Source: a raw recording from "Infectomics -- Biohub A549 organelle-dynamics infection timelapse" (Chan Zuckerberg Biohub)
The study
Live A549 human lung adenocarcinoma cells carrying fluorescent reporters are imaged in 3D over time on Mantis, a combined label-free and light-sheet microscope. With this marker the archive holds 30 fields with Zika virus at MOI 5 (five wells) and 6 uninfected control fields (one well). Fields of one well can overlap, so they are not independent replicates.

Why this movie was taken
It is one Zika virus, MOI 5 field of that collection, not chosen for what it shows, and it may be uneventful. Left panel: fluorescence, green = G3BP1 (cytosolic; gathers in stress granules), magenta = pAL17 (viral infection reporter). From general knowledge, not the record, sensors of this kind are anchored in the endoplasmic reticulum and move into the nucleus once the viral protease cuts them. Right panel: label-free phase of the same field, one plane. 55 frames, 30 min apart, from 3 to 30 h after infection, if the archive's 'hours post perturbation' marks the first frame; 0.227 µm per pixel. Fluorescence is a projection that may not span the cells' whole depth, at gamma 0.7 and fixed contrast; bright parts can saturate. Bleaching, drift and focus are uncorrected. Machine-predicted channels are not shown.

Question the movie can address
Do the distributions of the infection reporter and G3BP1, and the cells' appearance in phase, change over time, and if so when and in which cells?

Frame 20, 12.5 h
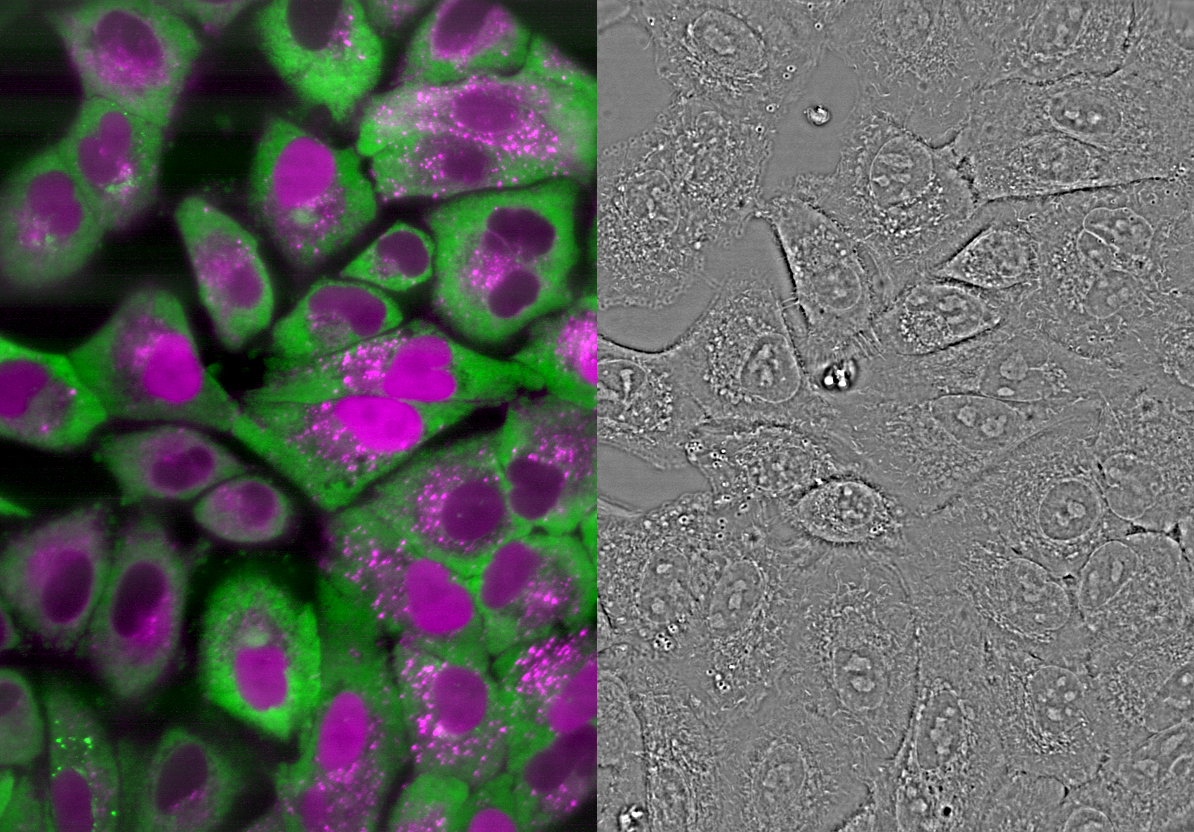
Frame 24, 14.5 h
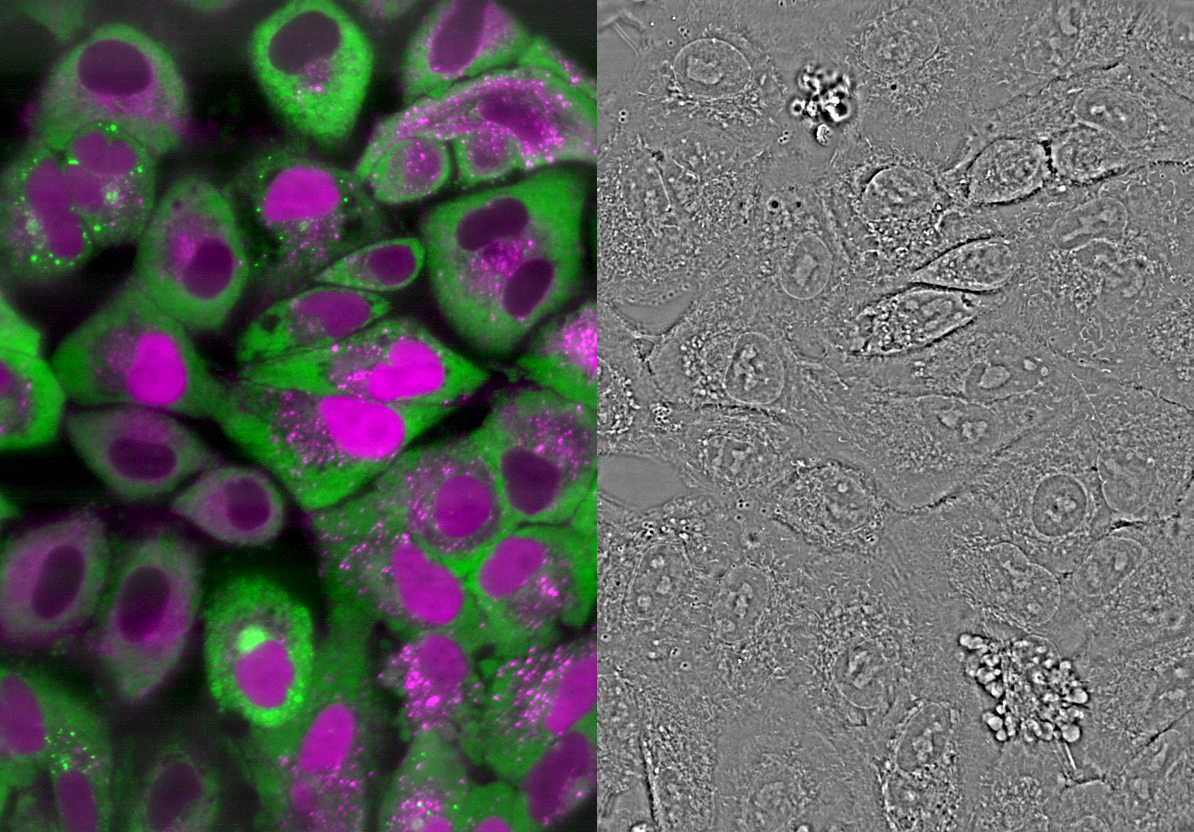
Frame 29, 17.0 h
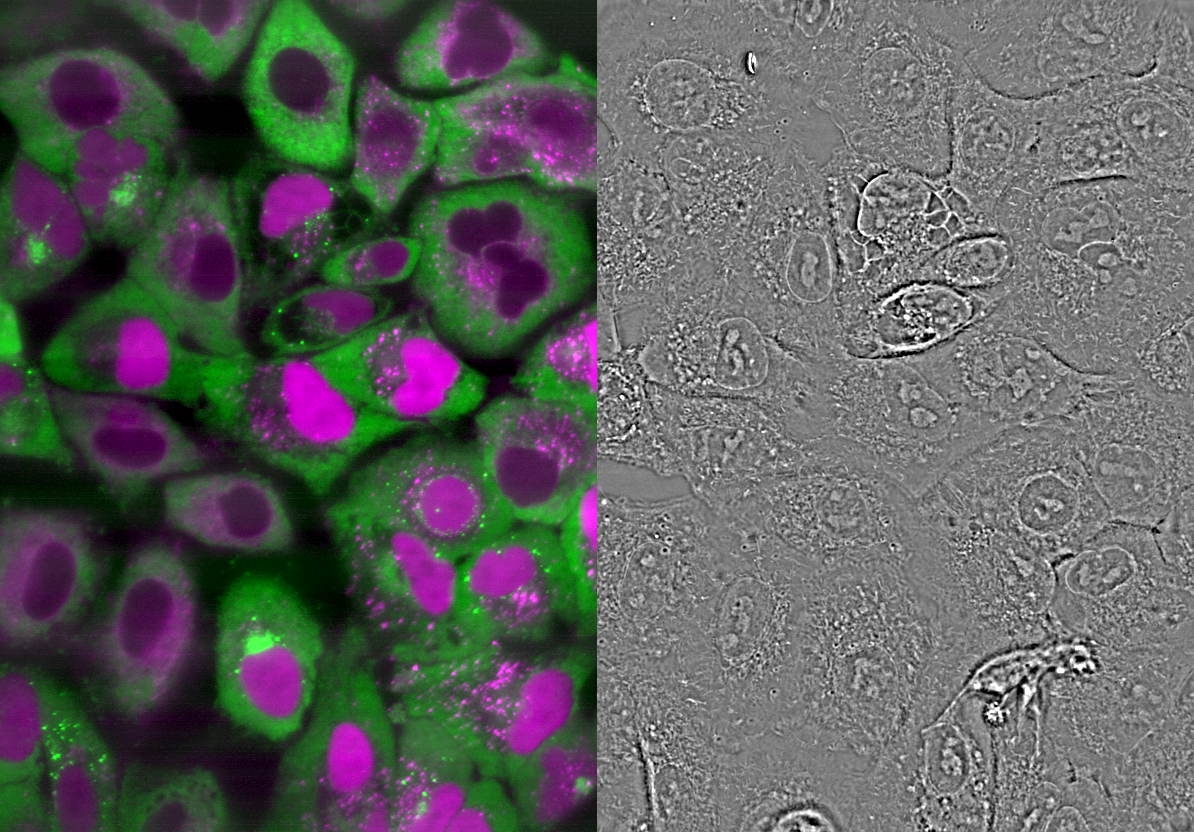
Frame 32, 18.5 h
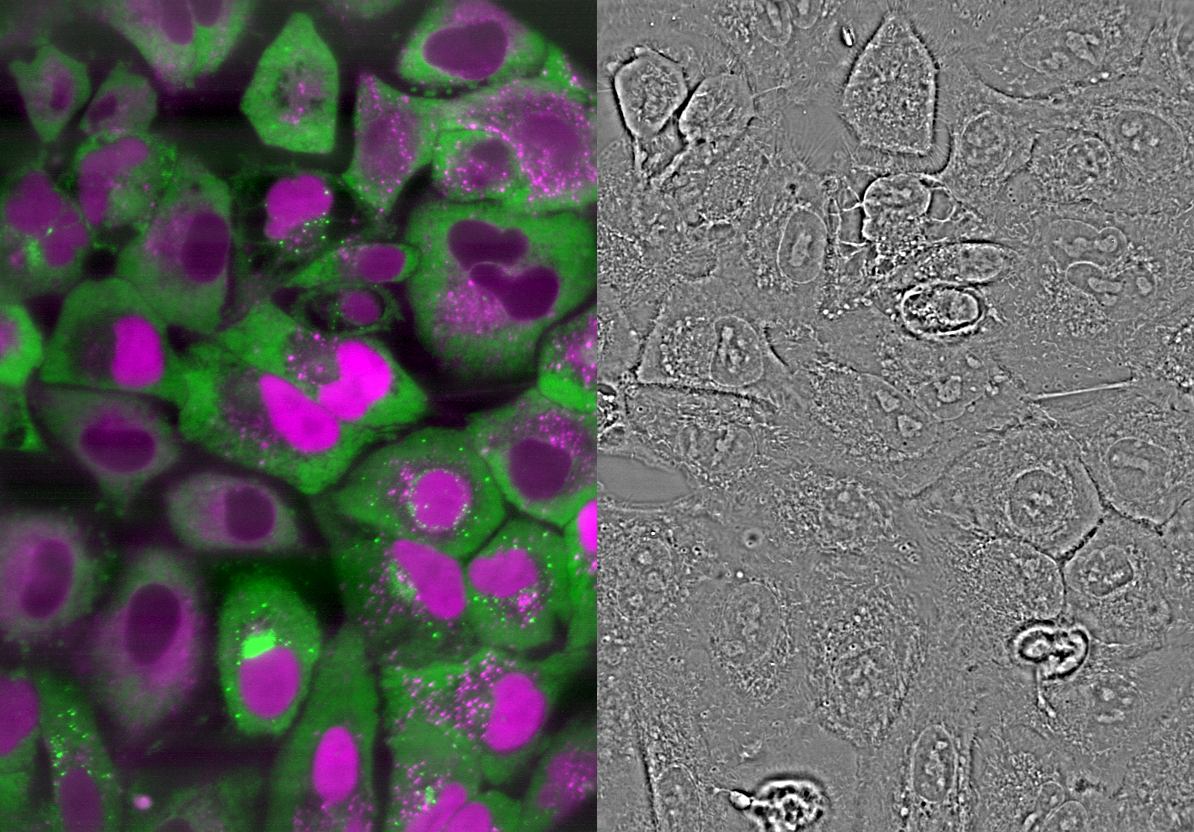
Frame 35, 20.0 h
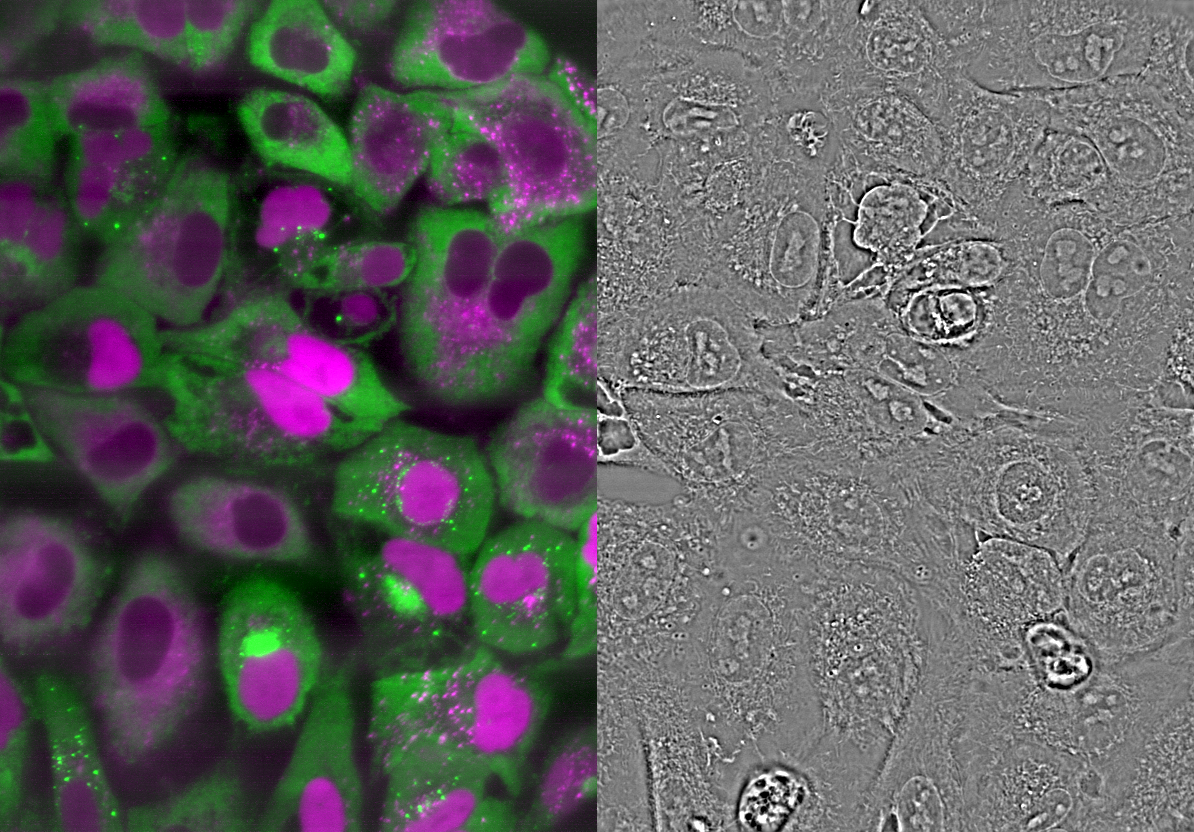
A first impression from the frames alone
One cell holds a dense juxtanuclear G3BP1 body for about 13 h alongside a brief burst of small granules. The frames show a faint body at 12.5 h becoming dense by 14.5 h and flattening to a bar against the nucleus, which squares off beneath it. It loosens at 25.5 h, just before death. At 15 h many fine peripheral puncta appear and have mostly cleared by 16 h while the body persists. Ordinary stress granules are known to be small, dispersed and reversible. I infer two G3BP1 assemblies with different turnover in one cytoplasm, perhaps an aggresome-like or viral-RNA-associated body at the centrosomal region plus canonical granules.

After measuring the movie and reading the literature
G3BP1 bodies beside nuclei shrink and regrow
In Zika-exposed cultures the stress-granule protein G3BP1 can gather into a large body beside the nucleus; in 4 of 9 hand-picked bodies its signal fell sharply within half an hour and then largely regrew, though the protein's whereabouts during the fall could not be shown.

The structure is real, but neither as solitary nor as steady as the first reader wrote. In the named cell G3BP1 gathers beside the nucleus from 12-12.5 h, while the infection reporter is already entering that nucleus. The site was at first poor in G3BP1 and rich in reporter, and rose from 0.60 to 1.52 times the cytoplasmic level between frames 19 and 22, so it is not merely thick cytoplasm. By frames 33-36 it covers about 50 µm2, with the nuclear edge flattened beneath.

Similar bodies were seen in all three other Zika wells opened, and by eye in neither of two uninfected fields from one well. An automatic count separated these poorly. One C5 body sits beside a reporter-dark nucleus, so the link to reporter-positive cells is not absolute.

The main correction concerns time. The target body lost 63% of its excess between frames 25 and 26 and 73% between 36 and 37, regrowing at the same place. Over nine hand-picked bodies, four showed a one-frame drop of at least 60% followed by at least 75% regrowth, in six events. A fifth is discounted because sharpness fell. One further drop regrew only partly, three had no valid regrowth, two bodies had none, and B5 gave no case.

Could the imaging produce this? Whole-field defocus is unlikely: sharpness was ordinary in 9 of 11 drops and nuclear reporter hardly changed in the main field. But signal around the body fell in all 11 drops and was clearly regained in the surrounding cytoplasm in only one. The projection's depth and type are unknown, and saturated pixels and gamma limit the numbers. Vertical movement out of the imaged depth is therefore a serious rival. Breakup into puncta at the site favours true dispersal. Drops did not cluster across cells (7 near-coincidences, 6.1 expected, p = 0.38), with little power.

What is seen is a juxtanuclear G3BP1 body whose signal can fall and return. What is inferred is that G3BP1 condenses reversibly in or near the viral replication area. The nearest opened paper shows G3BP1 with dsRNA in fixed Zika-infected Huh7 cells; compartments and aggresomes at this site are also known. Left as new is the live drop and regrowth, not found in a limited search. The first reader's lasting body beside transient granules is disfavoured, since the body itself loses signal in step with the 15 h granules, but a stable scaffold with exchanging G3BP1 is not excluded. No marker here identifies virus, RNA, ER or translation state.

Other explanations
(a) Body moving or flattening out of the imaged depth, so that drops are partly a projection effect (about 25%). For: signal near the body falls in 11 of 11 drops and is not regained around it; depth and type of projection unknown. Against: nuclear reporter almost unchanged in the target and neighbour (0.51 to 0.52, 0.52 to 0.52); whole-field sharpness ordinary in 9 of 11 drops (|z| below 2 in all three channels; exceptions C6 43-44 and C5 42-43); puncta appear at the site.
(b) First reader's two assemblies with different turnover: lasting aggresome-like body plus reversible granules (about 15%). For: size, single juxtanuclear site, flattened nucleus, aggresomes known in Zika-infected A549. Against: body signal itself fell 63% and 73% in the target and regrew; the 15 h granules thin in the same interval as the first fall. G3BP1 exchanging on an aggresome scaffold remains open.
(c) Cluster of ordinary stress granules (about 10%). For: breakup into puncta. Against: dense single body and rings.
(d) Field-wide disturbance. Drops of different cells fall within one frame of each other 7 times against 6.1 expected (p = 0.38): no clustering, but 11 events give little power.
(e) Over-expressed reporter aggregate. Against: not seen in bright uninfected cells, two fields of one well only.

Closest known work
Nearest: PMC6613768 (opened). Fixed Zika-infected Huh7, one day: G3BP1 diffuse in mock, strongly colocalised with dsRNA and partly with NS5 in infected cells; copurifies with replication complexes. Same: infection-linked relocation of G3BP1. Left as new: the live time course in A549 and the drop and regrowth.
PMC10754076 (opened): live Zika perinuclear main replication compartments, 50-300 µm2, rising from 16 h. Same: site, similar size. Differs: ER marker, HeLa time lapse; no G3BP in passages read.
PMC13288479 (opened): aggresomes at the centrosome with vimentin cage in Zika- and West Nile-infected A549. Differs: fixed; G3BP1 shown as granules in West Nile infection.
PMC10830107 (opened): G3BP1-dependent condensation of Zika and West Nile RNA; A549 used. Differs: no live body dynamics in passages read.
PMC5531678 (abstract only): Zika inhibits imposed stress granules.
Recalled, untested: oscillating stress granules in live hepatitis C-infected cells; not returned by a check.

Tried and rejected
1. Automated census: a check returned nothing; at the loose threshold of a check it failed to separate (two-frame tracks 15 and 18 in controls; 16, 27, 25, 28 in infected). Most strongest control hits on its contact sheet looked like thick corners or edges and rounded or dying cells. Thresholds of a check: 1.2 gave 5 and 9 control against 10, 16, 17, 13; 1.35 gave 1 and 3 against 7, 9, 12, 11; 1.5 gave 1 and 2 against 4, 6, 6, 7. Control hits there were not inspected one by one, so absence rests on viewing.
2. Puncta density: controls 3.2-5.8 per 10,000 px; infected movies peak at 10.2-14.0, but overlap controls at early frames.
3. Nine traces are hand-picked; the peak tracker can switch object (one C6 trace jumps at frame 32 and its later part is discounted). The C6 regrowth event starts from a small, fluctuating body (77-207).
4. Conservation test: against simple local dispersal.
5. My earlier argument that neighbours drop at different times is weak: the two main-field drops are only one frame apart and two C6 drops are adjacent. The clustering test was negative.
6. Periodicity and relaxation-type behaviour are not claimed: one cell only gives repeated intervals (3.0 and 3.5 h), and its third regrowth was partial.

